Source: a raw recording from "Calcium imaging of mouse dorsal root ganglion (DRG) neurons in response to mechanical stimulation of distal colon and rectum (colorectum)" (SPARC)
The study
The authors keep dorsal root ganglia (DRGs, T12 to S1) connected to the colorectum ex vivo in 32–34°C Krebs solution, stimulate the colorectum by distension, mucosal shear and then chemicals, and image sensory neurons to see which respond and in which ganglia they lie.

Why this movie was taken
It is one of many recordings made to survey responses ganglion by ganglion. This is the L1 DRG of a 20-week male in the zymosan group; the stimulus, read from the file name, is fluid flow along the colorectal lining. "Lyr1" is not explained. VGLUT2 neurons express GCaMP6f (brighter when calcium rises); widefield. Top: fluorescence as deposited, reduced. Bottom: same field, aligned, rise over baseline relative to surroundings (black none, white 4%), lightly smoothed; field-wide changes are hidden, and focus shifts, movement or debris can light it up. Rings or crescents on tissue shifts are probably dust. 175 frames, 0 to 34.8 s, one in 12 kept, so brief events can be missed. Stimulus onset and scale are not recorded. Few neurons serve the colon; the recording may be uneventful.

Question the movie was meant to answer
Do any neurons in this ganglion change their calcium signal during mucosal shear, and if so, which and when?

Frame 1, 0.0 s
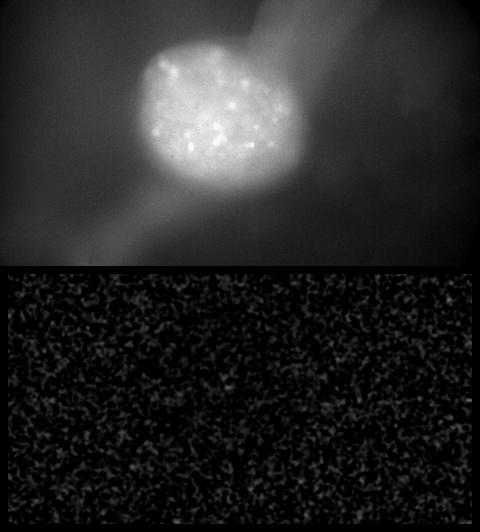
The L1 dorsal root ganglion holds the cell bodies of sensory neurons, each sending one branch to the periphery and another into the spinal cord. Here the ganglion is the bright oval body, and the paler bands leaving its opposite ends are probably the spinal nerve and dorsal root, though the frame does not show which is which. In colonic afferents, mechanical force on the endings opens ion channels, and spikes travel along the axon. When they invade the soma, voltage-gated calcium channels open and GCaMP6f brightens within a fraction of a second, then fades more slowly. The experiment asks whether fluid shear on the lining drives any of these neurons. L1 supplies skin and muscle too, so most of its cells should have no reason to respond; zymosan is used to inflame or sensitise the colon, which could lower thresholds.

At this moment the ganglion looks quiet. A few dozen somata stand out from a hazy glow of out-of-focus neurons, but static brightness reflects reporter level, depth and resting calcium, so it does not identify active cells. The rise-over-baseline map shows only fine-grained noise across tissue and bath alike; one slightly brighter speck within the ganglion is too weak to call a response.

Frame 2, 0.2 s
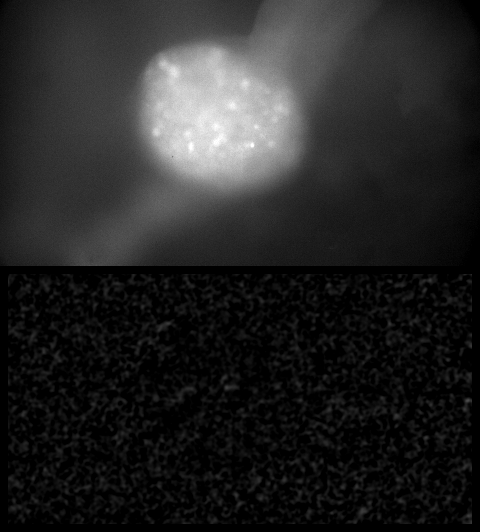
No neuron in the ganglion gives a convincing calcium response over this fifth of a second. The bright somata look the same in the fluorescence image. The rise map adds only a few faint streaks within the ganglion, far below the 4% ceiling.

The streaks are thin and curved, and at least two lie close to bright somata near one margin of the ganglion. A spiking neuron should fill in as a compact, soma-sized spot, because calcium entering through its membrane spreads through the cytoplasm. Edge-like arcs appearing together are more probably a slight shift or focus change of the tissue, perhaps from bath flow or pull on the attached nerve.

The central speck noted earlier is still there but has not grown. That makes pure random noise less likely, yet residual misalignment or a small resting fluctuation explains it as well as firing does. Whether shear has begun cannot be told.

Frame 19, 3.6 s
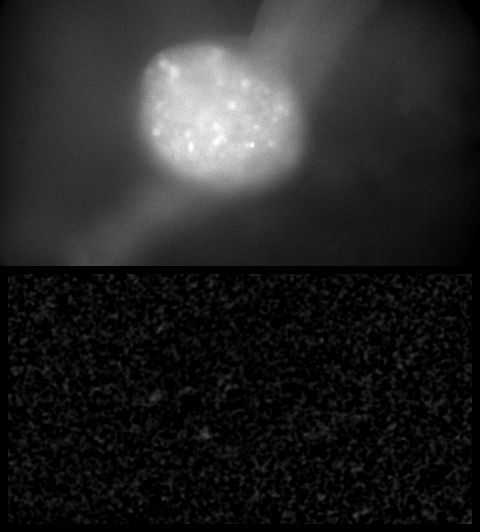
No neuron gives a clear response in these 3.4 s, but two faint, soma-sized patches in the ganglion are now worth following. One lies on a bright soma at the margin, the other in the hazy tissue toward the nearer nerve or root, where no distinct soma stands out. The second begins to lift at about 2.6 s and reaches roughly 0.8% by 3.6 s; the first strengthens only at the end. Both are more compact than the earlier streaks, as expected if calcium is starting to rise throughout a cell body, and an out-of-focus neuron would look especially weak because surrounding glow dilutes its signal.

Both remain far below the 4% ceiling, yet by 3.6 s they stand slightly above anything in the bath, where there are no neurons. The ganglion holds its position through this interval, so a fresh shift is a poor explanation for the second patch; the first sits on a bright soma, where a tiny displacement or focus change shows most, and is harder to read. Firing would be supported if either patch kept brightening in place and then faded slowly. The other somata look unchanged, so there is no sign of broad recruitment.

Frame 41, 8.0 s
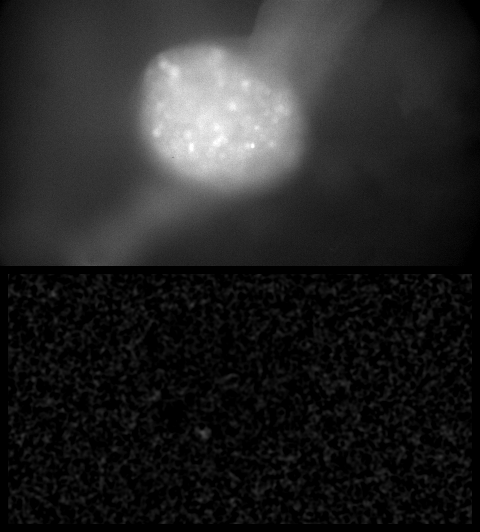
One neuron is now the best candidate for a real response, and it rises twice. The hazy patch toward the nearer nerve or root peaks near 0.9% at about 4.2 s, sinks into the noise by 5.0 s, lifts again at the same spot from about 6.0 s, peaks near 1.4% at 6.8 to 7.0 s and has lost about 40% of that by 8.0 s. A compact rise that recurs in place within a few seconds fits two bursts of spikes: calcium enters the soma, GCaMP6f brightens, and the signal falls as calcium is cleared. The peak stays well below 4%, as expected if the cell lies deep and surrounding glow dilutes its signal.

The ganglion makes one small shift at about 4.4 s, as the first rise is ending, so that fall is not pure calcium clearance for certain. During the second rise the tissue holds still, which makes firing probable. The marginal patch stays weakly raised on its bright soma, so small displacement still explains it better, and a thin arc elsewhere at 8.0 s shows that some movement artefact persists. Repeated firing could be shear-evoked or spontaneous; without stimulus timing, the two cannot be separated. No other neurons join in.

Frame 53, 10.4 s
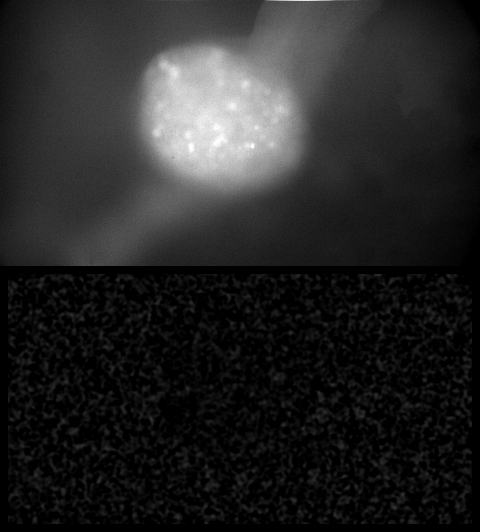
The candidate neuron's calcium signal drains back to baseline, and no other cell has taken its place. Its patch is still visible at 8.0 s, weak at 8.4 to 8.8 s, and returns to the background level only by about 10 s. The fall from the peak near 7 s has therefore taken about 3 s, with half lost in little more than the first second. This fits the end of a spike burst, with pumps and exchangers clearing calcium and GCaMP6f releasing it. The ganglion barely moves during the decline, so firing is now probable, though spikes themselves are not recorded.

The thin arc has also vanished, so the ganglion is steadier. A separate small area, on the marginal side of a bright soma about three cell diameters from the candidate, reads below its surroundings, most clearly at 8.8 s. It could be a cell whose calcium was higher during the baseline, or an out-of-focus or slightly displaced patch. If shear is under way, it is not driving sustained firing in any neuron detectable here.

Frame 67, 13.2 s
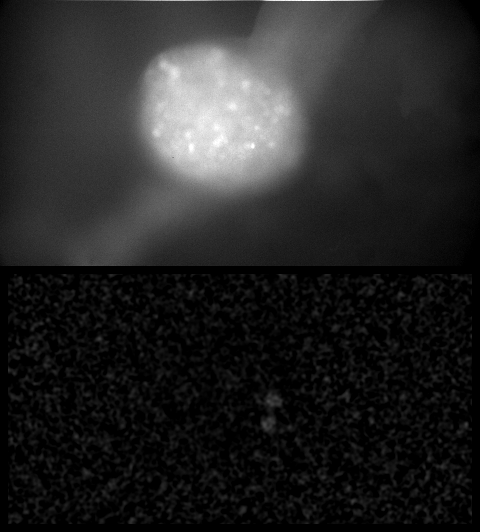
Two neighbouring neurons, on the far side of the ganglion from the earlier candidate, now start to raise their calcium together. At 12.8 s there is at most a trace, but by 13.2 s two compact, roughly soma-sized patches have appeared, each at about 0.75%, already clear of the surrounding noise though still below the candidate's peak near 7 s. An onset within about half a second fits spikes invading the somata, opening calcium channels and brightening GCaMP6f.

Their joint onset suggests a shared drive, perhaps two afferents with endings reached by the same mechanical stimulus; neuron-to-neuron interaction through gap junctions, involving satellite glia, has been reported from calcium imaging of mouse DRG in vivo (cited in PMC9916822) but cannot be tested here. The ganglion holds its position as they brighten, and their filled shapes are unlike the edge arcs seen early on, so tissue movement is an unlikely cause. A single frame cannot settle this; gradual decay in place would favour firing.

The earlier candidate stays silent, and no wider recruitment is visible.

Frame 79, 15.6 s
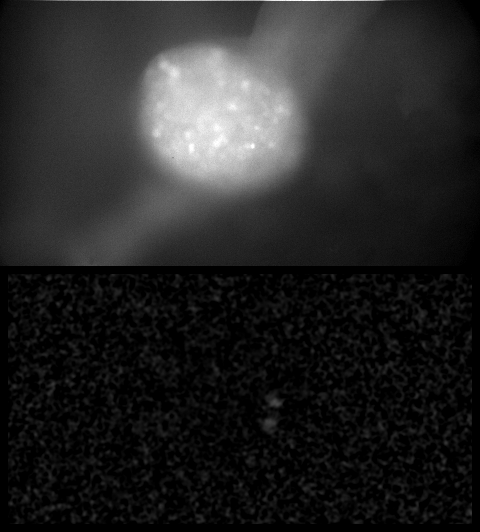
The two neighbouring neurons behave as firing afferents should: their calcium rises quickly, stays raised for about a second, then starts to fall. Both somata are brighter by 13.6 s than at 13.2 s and hold through about 14.8 s, when the cell of the pair closer to the earlier candidate is the stronger, near 1.5% against 1.1 to 1.2% in its neighbour. Both then dim together, to a little over half in the stronger cell and about two thirds in the other by 15.6 s. A plateau of this length probably reflects spikes repeated over roughly a second, followed by slowing or silence while pumps clear the calcium.

Two filled, fixed spots with this shared time course, in a ganglion that is not moving, make a tissue shift or focus change unlikely. The matched timing favours a common drive, or coupling between the cells, over chance. Shear is a plausible drive, but its onset is unknown. No other neuron joins, so any recruitment is sparse, as expected where few cells serve the colon.

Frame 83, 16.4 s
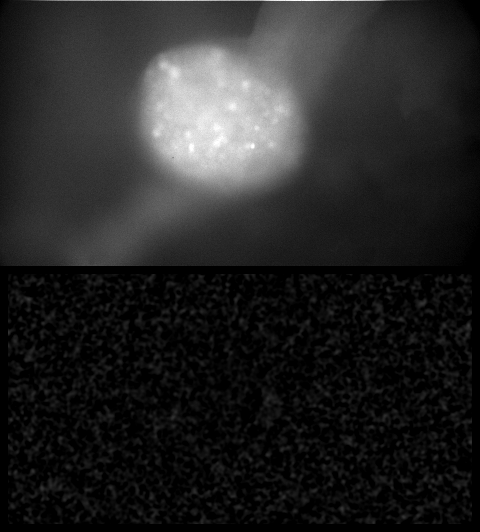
The two neighbouring neurons are returning to rest: their calcium falls steadily in both somata, with no renewed rise. Both remain distinct and about equally bright at 15.8 s, when each is near half its peak, and both are dimmer by 16.0 s. By 16.2 to 16.4 s only a faint haze remains across the pair, hardly above noise. Counting from the end of the plateau, half the signal goes in about one second and most of it in about one and a half, which fits the end of firing, with pumps and exchangers clearing calcium and GCaMP6f releasing it. The whole event lasted about 3.5 s, so the drive was probably transient, or the afferents adapted quickly.

This decay in place supports firing. The patches are two separate filled spots about two cell diameters apart with a dip between them, so they are probably two cells; two spots at matching places rise together in other recordings of this ganglion as well, including some at a different focus. No other neuron responds and the earlier candidate stays quiet. Without the stimulus timing, this cannot be tied to the start or end of shear.

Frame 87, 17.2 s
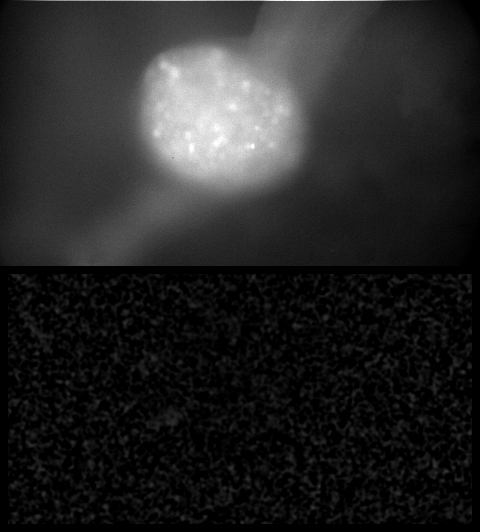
A new weak site lights up as the neighbouring pair finishes its decay, and it is not the earlier candidate neuron. It lies about three cell diameters from that cell, nearer the margin and beside a small dark speck, at the area that read below its surroundings around 8.8 s. A faint patch is hinted at there at 16.4 s, is clearest at 16.6 to 16.8 s and is still present, though broader, at 17.2 s, never above about 0.6% on average. The candidate itself stays silent, so its two rises near 4 and 7 s remain its only ones so far. Only a small remnant of the pair persists at 16.6 to 16.8 s, consistent with calcium clearance.

The new site could be a deep neuron slowly taking up calcium, since blur would make it wide and weak. But no distinct soma is visible there, the patch has no sharp onset, and it has moved from dim to bright over several seconds while the ganglion slowly drifts, so a gradual focus or position change is at least as likely. Broad recruitment is still absent.

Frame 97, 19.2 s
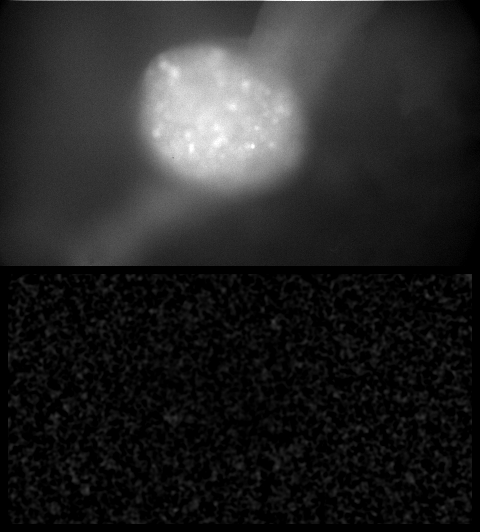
No neuron fires clearly in these two seconds; the only change is at the weak site beside the dark speck. Its patch tightens by 17.6 s, stays compact through 17.8 s at about 0.6%, dips to half of that by 18.6 s and is partly back by 19.0 to 19.2 s, though too faint to stand out well from the noise. A short burst followed by calcium clearance would give a fall, but it should then reach baseline, and this site only fluctuates around a slightly raised level.

No distinct soma is visible there, and the patch keeps no stable outline. The speck travels with the tissue, so tissue sliding past it is not the cause; slow drift or a focus change across an uneven part of the ganglion remains as plausible as a deep neuron with a small, noisy calcium rise.

The pair stays at rest, which suggests one transient event rather than sustained drive, and the earlier candidate neuron is silent. No other neuron is recruited.

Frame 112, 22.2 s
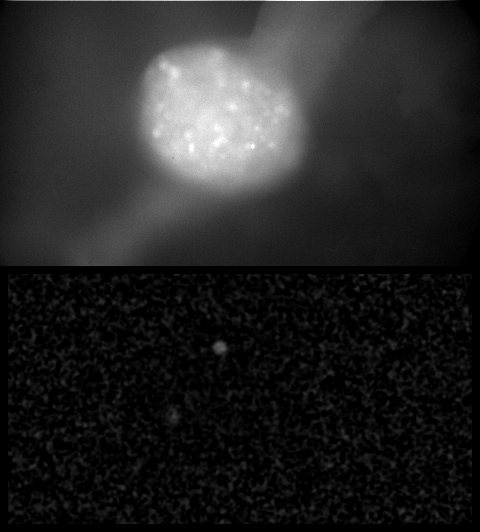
A different neuron, between the ganglion's centre and its margin in the half opposite the earlier candidate, now raises its calcium strongly. Its soma is silent at 21.2 s, raised by 21.6 s and brighter still at 22.2 s as a round, filled spot at about 1.3%, close to the peak of the stronger cell of the pair. This fits a spike train starting within about 0.4 s and continuing, so that calcium enters faster than it is cleared. Bright somata elsewhere show no edge signals, which makes tissue shift an unlikely cause; a lone cell responding suits sparse colonic innervation, but spontaneous firing remains possible without stimulus timing.

The weak site beside the dark speck stays slightly raised, but differently: it is broad through 20.2 and 20.8 s and somewhat tighter by 22.2 s, hardly stronger on average. This slow, shape-changing signal is more probably drift than firing, although slow calcium build-up in a deep cell is not excluded. The pair and the candidate neuron that rose near 7 s stay quiet.

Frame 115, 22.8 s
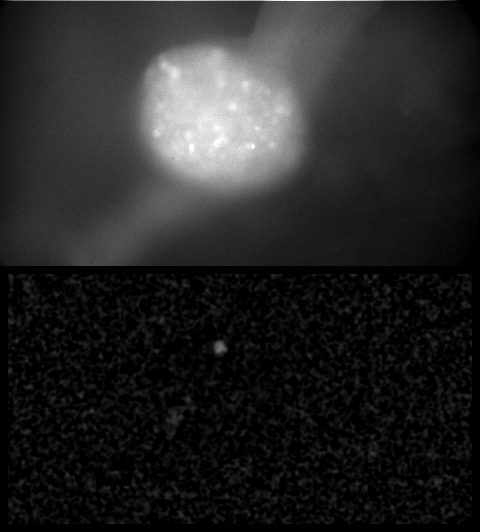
The newly active neuron is holding its calcium high rather than recovering, so it is probably still firing. Its soma stays a compact spot at roughly 1.3 to 1.5% from 22.2 through 22.8 s, edging upward, fixed in place over a faint soma in the fluorescence image. It has now been raised for at least 1.2 s. A single brief burst should already be fading by now, so the plateau suggests repeated spikes whose calcium entry matches or slightly exceeds removal by pumps and exchangers. A slow-clearing soma after one strong burst could look similar, and the decay will help separate these.

The weak site beside the dark speck stretches from 22.4 s into a ragged streak running toward a bright soma. One firing cell should keep its outline, so this strengthens the case for slow drift or focus change, although overlapping weak signals from deep cells remain possible.

The pair and the candidate neuron that rose near 7 s stay quiet, and no other neuron joins.

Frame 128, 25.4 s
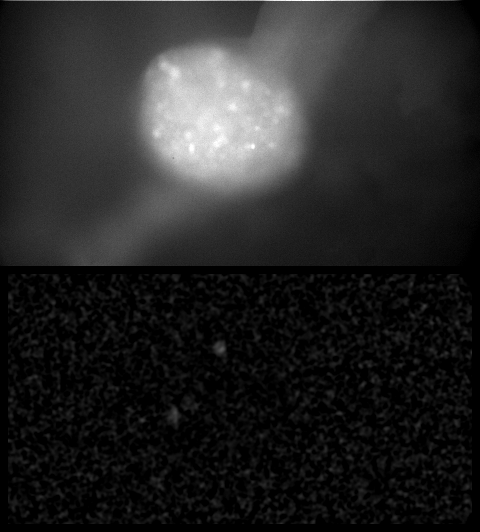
The active neuron's calcium is falling slowly, so its firing has probably slowed or recently stopped. Its soma holds near its peak through about 24.0 s, then dims modestly and by 25.4 s is still a filled spot at about two thirds of its peak, in the same place over the same faint soma. It has now been raised for nearly 4 s. The neighbouring pair lost half their signal in about a second once they began to fall, so GCaMP6f here can report somewhat faster recovery. Continued spikes at a lower rate, as in an adapting afferent, would explain the difference, but a cell with slower calcium clearance would look the same.

The site beside the dark speck stays ragged, then narrows into a brighter elongated streak by 25.0 to 25.4 s, with a fainter patch beside it on a bright soma. This changing outline still favours drift over firing. The pair and the candidate neuron that rose near 7 s stay quiet, and no other neuron is recruited.

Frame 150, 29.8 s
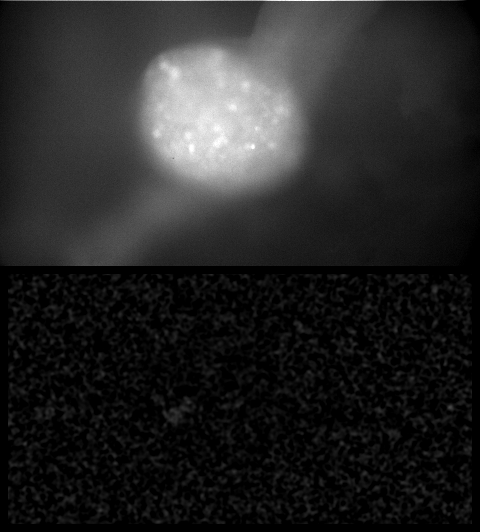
The active neuron has returned to rest. Its soma dims steadily from 25.4 s, is only a faint remnant by 26.8 s and is lost in noise by about 27.6 s, with no convincing return by 29.8 s. The whole event lasted roughly 6 s: a fast rise, a plateau of about 2 s, then a decline of about 3 s. That course fits a spike train that wound down while calcium was pumped out. Because the fall is smooth, with no renewed rises, slow clearance after firing stopped explains it as well as low-rate spiking.

The site beside the dark speck does not recover. It stays weakly raised throughout and by 29.8 s is two-lobed, with one lobe on a neighbouring bright soma. A signal that has persisted for more than 10 s with a changing outline, in a ganglion that is slowly drifting, suggests gradual displacement or focus change, though slow calcium elevation in deep neighbouring cells is possible. The pair and the candidate neuron that rose near 7 s stay quiet, and no new neuron is recruited.

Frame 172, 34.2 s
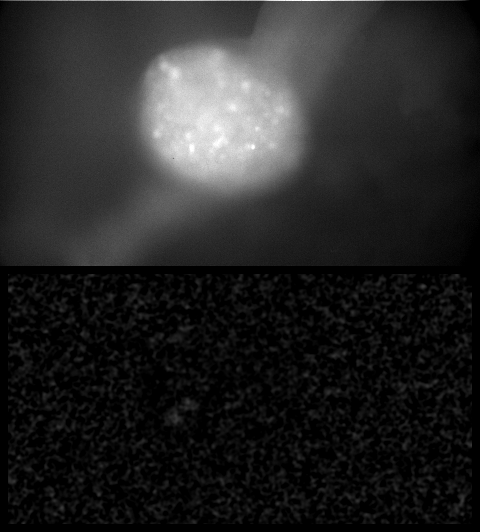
No new neuron clearly fires over these 4.4 s, and the four cells with the best evidence of firing stay at rest: the candidate that rose near 4 and 7 s, the pair, and the single later responder. The pair and the later responder each show one episode, and the candidate two close together, so none has been driven repeatedly through the recording.

The site beside the dark speck remains weakly raised, now for more than 15 s. It varies in strength and outline but keeps returning to two lobes, one beside the speck and one on a bright soma, more distinct by 34.2 s. Two deep neurons with slowly cleared calcium are possible. With no sharp onset or decay, and a ganglion that has drifted slowly in one direction, displacement or focus change is more likely. A faint patch near a bright soma at the opposite margin only flickers, so it is no response.

Near the recording's end, activity is sparse: four probable responders, active at about 4 to 7, 13 and 21.5 s. Without the stimulus timing, neither shear nor zymosan can be credited.

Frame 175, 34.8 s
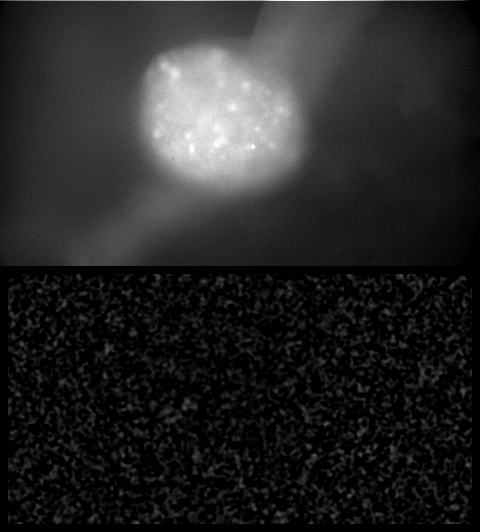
The ganglion ends the recording without any new neuron firing. The candidate that rose near 4 and 7 s, the pair and the later responder all stay at rest.

The two lobes beside the dark speck persist through 34.6 s, the one nearer the speck weakening first, and at 34.8 s both are barely separable from noise. That noise rises in the last frame over tissue and bath alike, so it is not neuronal, and it prevents reading the fading as calcium clearance. Whether this site is two deep neurons or slow drift stays unresolved, with drift the likelier.

For the question asked, the later responder very probably fired, as did the two neighbouring cells at about 13 to 16 s; the early candidate probably did, more clearly near 7 s than near 4 s. The remaining visible somata gave no clear response. Such sparse activity is compatible with the few colonic afferents expected here, but spontaneous firing would look the same. Linking it to shear needs the flow timing, and ideally repeated responses to repeated flow; a zymosan effect needs control animals.

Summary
The L1 ganglion houses sensory neurons whose spikes, started at peripheral endings, can invade the soma, open calcium channels and brighten GCaMP6f. Pumps and exchangers then clear the calcium. Over 34.8 s most visible somata stayed quiet. One neuron in the hazy tissue toward one nerve or root rose weakly to about 4.2 s, fell, rose again from about 6.0 s to a peak near 1.4% at 7.0 s, and was back at baseline by about 10 s. Two neighbouring cells across the ganglion rose together from about 12.8 s, peaked at 1.2 and 1.5% around 14.4 s and faded by about 16.4 s. One other neuron was silent at 21.2 s, raised by 21.6 s, near 1.5% from 22.4 to about 24 s, and lost in noise by about 27.6 s. These were filled spots that kept their place, as expected for spike trains. A separate site beside a dark speck, about three cell diameters from the first neuron, stayed weakly raised from about 16.4 s until nearly the end, changing shape; slow drift is likelier than firing. No broad recruitment appeared.

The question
The movie answers this partly. Four cells probably changed their calcium signal: one at about 3 to 4.5 s and, more clearly, 6 to 9 s (best at 6.8 s); a neighbouring pair from 12.8 to 16.4 s (best at 13.6 to 14.8 s); and one from 21.6 to about 27 s (best at 22.2 to 24.0 s). Compare the quiet map at 10.4 s. The site beside the speck (17.2 and 22.8 s) is unresolved. Whether shear caused any of this cannot be told, because flow onset is unknown and these neurons are not shown to supply the colon. Two spots at the pair's positions also rise together in another shear recording and in two probable distension recordings of this ganglion, at different times, so their activity is not specific to this run. Brief, weak or deep responses may have been missed.

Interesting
1. The pair rose and fell together, here and in three other recordings of the ganglion, two of them at a different focus. That makes one soma going in and out of focus unlikely. They could share a stimulus, fire spontaneously under a common influence, or be coupled; gap-junction-mediated interaction between DRG neurons, involving satellite glia, has been reported in mice (cited in PMC9916822). If mechanically driven by both stimuli, they would fit the muscular-mucosal class, which responds to shear and distension (PMC6513768). Firing is very probable, coupling a guess. Stimulus-timed full-rate traces, a gap-junction blocker applied at the ganglion, or stimulating one cell alone would separate these.

2. The late responder took about twice as long as the pair to lose half its signal after the plateau, roughly 2 s against 1 s. This could mean a spike train that slowed gradually, or slower calcium clearance. The difference is fairly clear, its cause is not. Recording spikes with calcium, or evoking a fixed spike train in both cells, would tell.

3. The early neuron rose twice about 3 s apart, the only repeat seen here. The first fall coincides with a small shift of the ganglion, but the second rise came while the tissue was steady. Two bursts are probable, shear-evoked or spontaneous. Repeating the flow at known times would decide.

